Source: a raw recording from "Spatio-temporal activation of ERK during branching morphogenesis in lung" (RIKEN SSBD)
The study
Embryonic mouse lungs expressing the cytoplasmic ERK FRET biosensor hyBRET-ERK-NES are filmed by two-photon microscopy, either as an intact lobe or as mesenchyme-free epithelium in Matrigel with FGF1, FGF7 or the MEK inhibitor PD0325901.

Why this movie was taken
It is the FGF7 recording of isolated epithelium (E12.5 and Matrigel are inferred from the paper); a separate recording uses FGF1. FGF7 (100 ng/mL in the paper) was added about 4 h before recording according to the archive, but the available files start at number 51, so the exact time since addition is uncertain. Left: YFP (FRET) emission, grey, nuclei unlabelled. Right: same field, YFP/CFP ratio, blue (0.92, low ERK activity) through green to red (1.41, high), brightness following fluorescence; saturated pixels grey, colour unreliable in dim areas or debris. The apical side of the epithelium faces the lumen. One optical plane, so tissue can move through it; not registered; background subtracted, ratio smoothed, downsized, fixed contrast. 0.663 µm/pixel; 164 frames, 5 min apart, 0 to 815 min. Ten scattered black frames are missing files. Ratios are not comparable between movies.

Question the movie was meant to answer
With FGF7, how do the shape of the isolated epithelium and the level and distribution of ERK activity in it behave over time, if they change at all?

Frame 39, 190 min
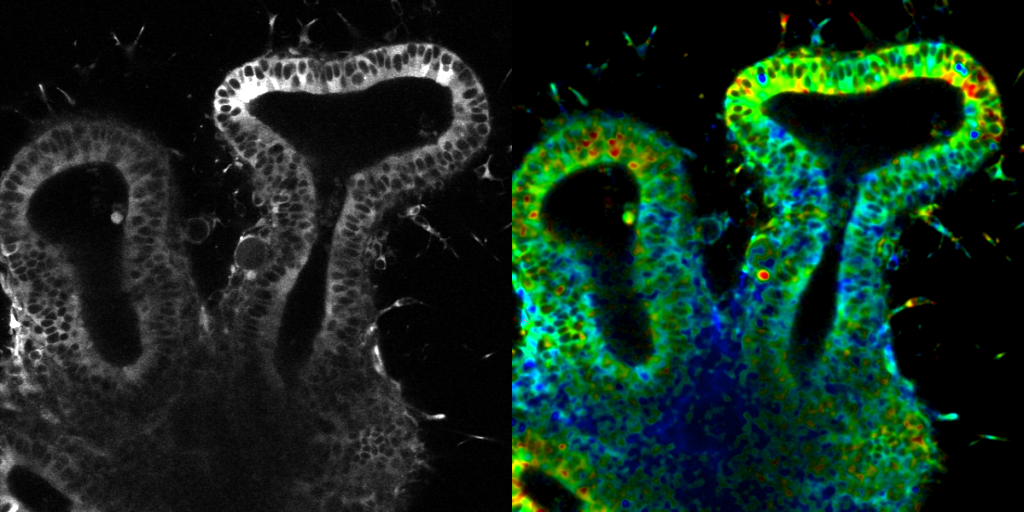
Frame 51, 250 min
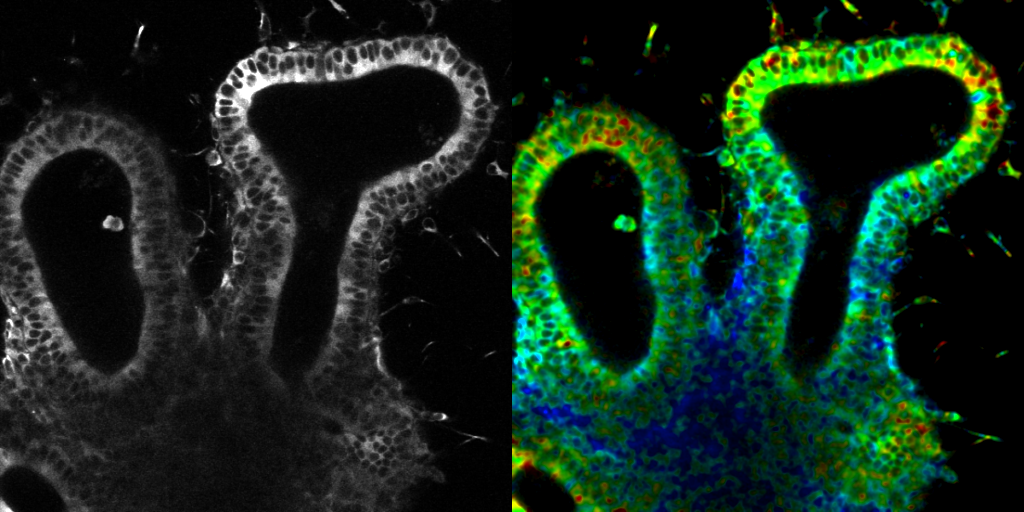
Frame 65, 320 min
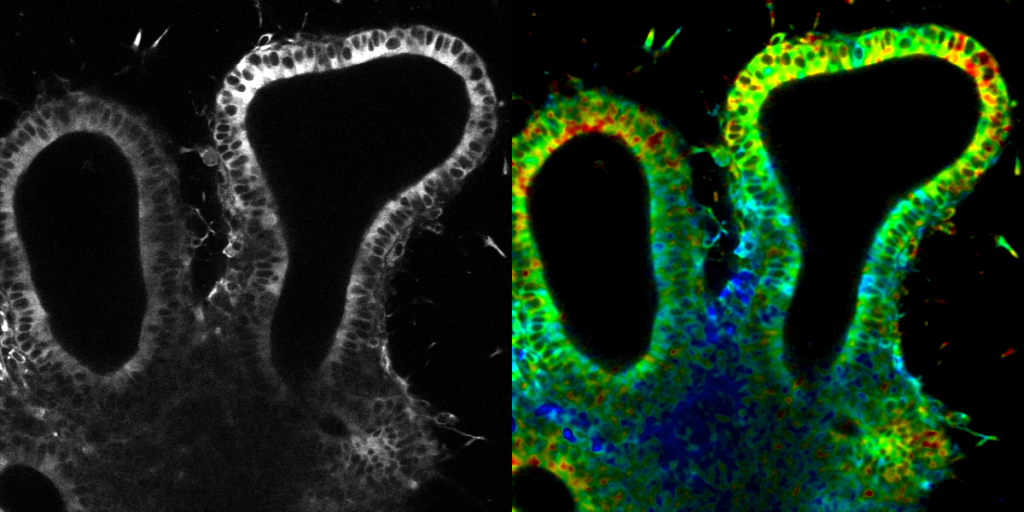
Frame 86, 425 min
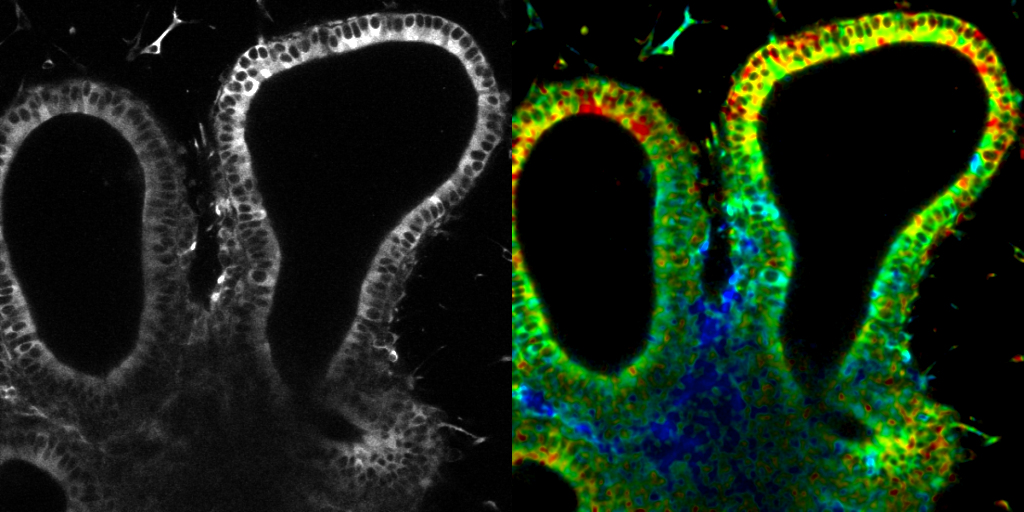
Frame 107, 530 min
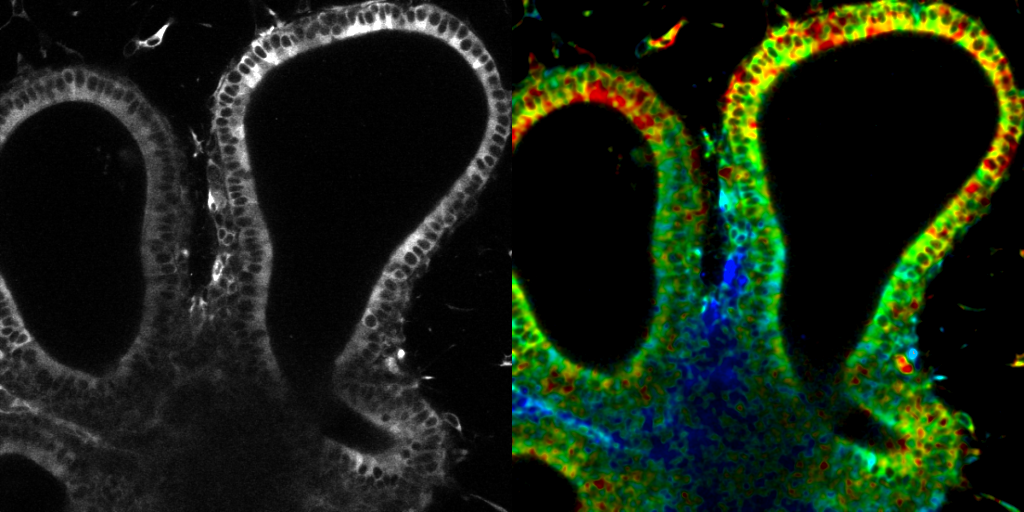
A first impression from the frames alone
The ERK map seems to remember two lobes after the cleft has flattened. Seen: the cleft is almost flat by about 190 min, yet the highest ratios remain in one former lobe. As that sac rounds, the other shoulder gains high cells (about 250–415 min), leaving two flanking peaks with a less active middle. Later, about 530–605 min, high cells also occupy the middle of the cap. Inference: ERK domains may be inherited cell states that outlast the geometry that accompanied them, then merge hours later into a single cap domain. Residual corner curvature could instead explain the two peaks.

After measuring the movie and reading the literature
One lobe kept high ERK; memory unproven
As one two-lobed lung tip inflated into a round sac, one former lobe kept clearly higher ERK activity than the flattened middle for about five hours, the other showed only a weak excess that was absent before the cleft flattened, and the movie cannot say whether the tissue remembered its lobes or followed its remaining bends.

The test that would separate memory from shape did not decide. In this one tip, right-minus-middle ERK ratio and curvature both decline slowly; once the slow trend is removed they do not co-vary reliably (whole wall r=-0.12 and +0.15), and the apparent lag ranges from -25 to 315 min depending on windows and baseline. I therefore claim neither memory nor curvature control as shown.

What is seen: the right tip starts as two lobes and, in FGF7, inflates into a smooth sac. I unrolled its distal wall and followed wall material by optical flow. The right former lobe stays above the former cleft in 11 of 11 half-hour blocks between 190 and 520 min, in every version of the measurement. The difference falls from +0.083 to +0.004 by 530-605 min because the middle rises from 1.170 to 1.287.

The left lobe is different. Averaged over the whole wall it exceeds the middle weakly, in 9 of 11 blocks by position and 11 of 11 on the material, so two unequal flanks exist; in the apical band only 3 and 6 of 11 are positive. Before the cleft flattened, from 20 to 150 min, the left lobe was level with or below the cleft. Its later excess therefore cannot be a simple remnant of two ERK lobes. This is the main argument against the reader's inference.

For residual curvature: the cleft is shallow rather than gone at 190 min, and at 350-415 min both shoulders are still much more curved than the middle, with spatial r=0.57. Against: ratio contrast rose slightly while curvature contrast fell early, the lobes were similarly curved but unequal in ERK, and the correlation vanished late. In the FGF1 sac, corners of the flattened end became the high spots, yet its most curved end was the lowest.

For a carried state in the right lobe: its peak stays on the same wall material from 165 to 475 min, but the curvature peak shifts similarly, and no single cells were tracked.

Processing could contribute. The data are one unregistered plane with smoothed, colour-coded ratios; the ratio rises across the field; and the cap is cut by the frame during the merging. Clipping is small and YFP shows no bleaching trend, but CFP is unavailable.

The nearest paper opened, PMC11364422, already reports a curvature-ERK correlation with FGF10. What remains new is a single time course and an unexplained inequality of two lobes. The source paper could not be read.

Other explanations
1. Carried high state in the right lobe (about 30%). FOR: by optical flow the right peak stays on the same wall material (s0 0.91-0.94, then 0.88) from 165 to 475 min; its ratio rises 1.249 to 1.290 by 530-605 while curvature there falls 0.063 to 0.018/um; most window choices give a delay. AGAINST: the curvature peak shifts the same way (1.02 to 0.80), so cells and shape are not separated; flow follows wall material, not identified cells; rising absolute ratio is shared by the whole cap.

2. Memory of both lobes, as written (about 7%). FOR: material-frame L-M is positive in 11 of 11 blocks from 190 to 520 min. AGAINST: the left lobe was not above the cleft in 20-150 min, so its later excess cannot be simple persistence; absent in the apical band in most blocks.

3. General ratio rise crossing the red threshold. A contributor to the 'merging' in colour, not a full cause: M rises +0.117 and R +0.039.

4. Field position, depth, out-of-plane motion or unequal bleaching (about 13%). FOR: one plane, unregistered, right lobe near the field edge, left wall brighter (0.73 against 0.62). AGAINST: low-ratio wall at similar x; the bias fades while the lobe stays at the edge; no YFP bleaching trend. CFP cannot be checked.

Remaining 10%: other causes, such as local ligand access.

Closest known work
Nearest, opened: PMC11364422. Mesenchyme-free lung epithelium with FGF10 and an ERK FRET sensor; ERK correlates with cross-sectional curvature at E12.5 (R2=0.41) and E13.5 (0.45), not E14.5 (0.0031); suggests segments differ in intrinsic FGF reactivity. Same: tissue, sensor class, curvature-ERK relation. Differs: FGF10, measured after 18 h, no cleft followed over time in the passages read. Left as new: only the time course in one flattening tip and the unequal lobes.
PMC6437130 (opened): FGF7 at 100 ng/mL makes isolated E13.5 tips grow into a cyst; same shape outcome, over days, no ERK map in the passages read.
PMC9536751 (not opened, abstract): tension and luminal pressure alter FGF10 budding; no ERK map in the abstract.
PMC6156511 (not opened, abstract): tip cells move faster than cleft cells, controlled by FGFR2-ERK1/2; no flattening cleft.

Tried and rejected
My first reading, that the contrast simply follows curvature with little lag, was withdrawn after the detrended and window-sensitivity tests. Lumen kymograph before frame 24 rejected: outline incomplete (D jumps 142 to 205 px); fixed boxes and an outer rim were used instead. Left-cap reference after 530 min rejected, as tissue had probably left the box. First FGF1 unrolling failed, redone; its lower bud picked the wrong lumen and was dropped (visual only). Basal curvature and depth are noisy and invalid once the cap is cut by the frame.

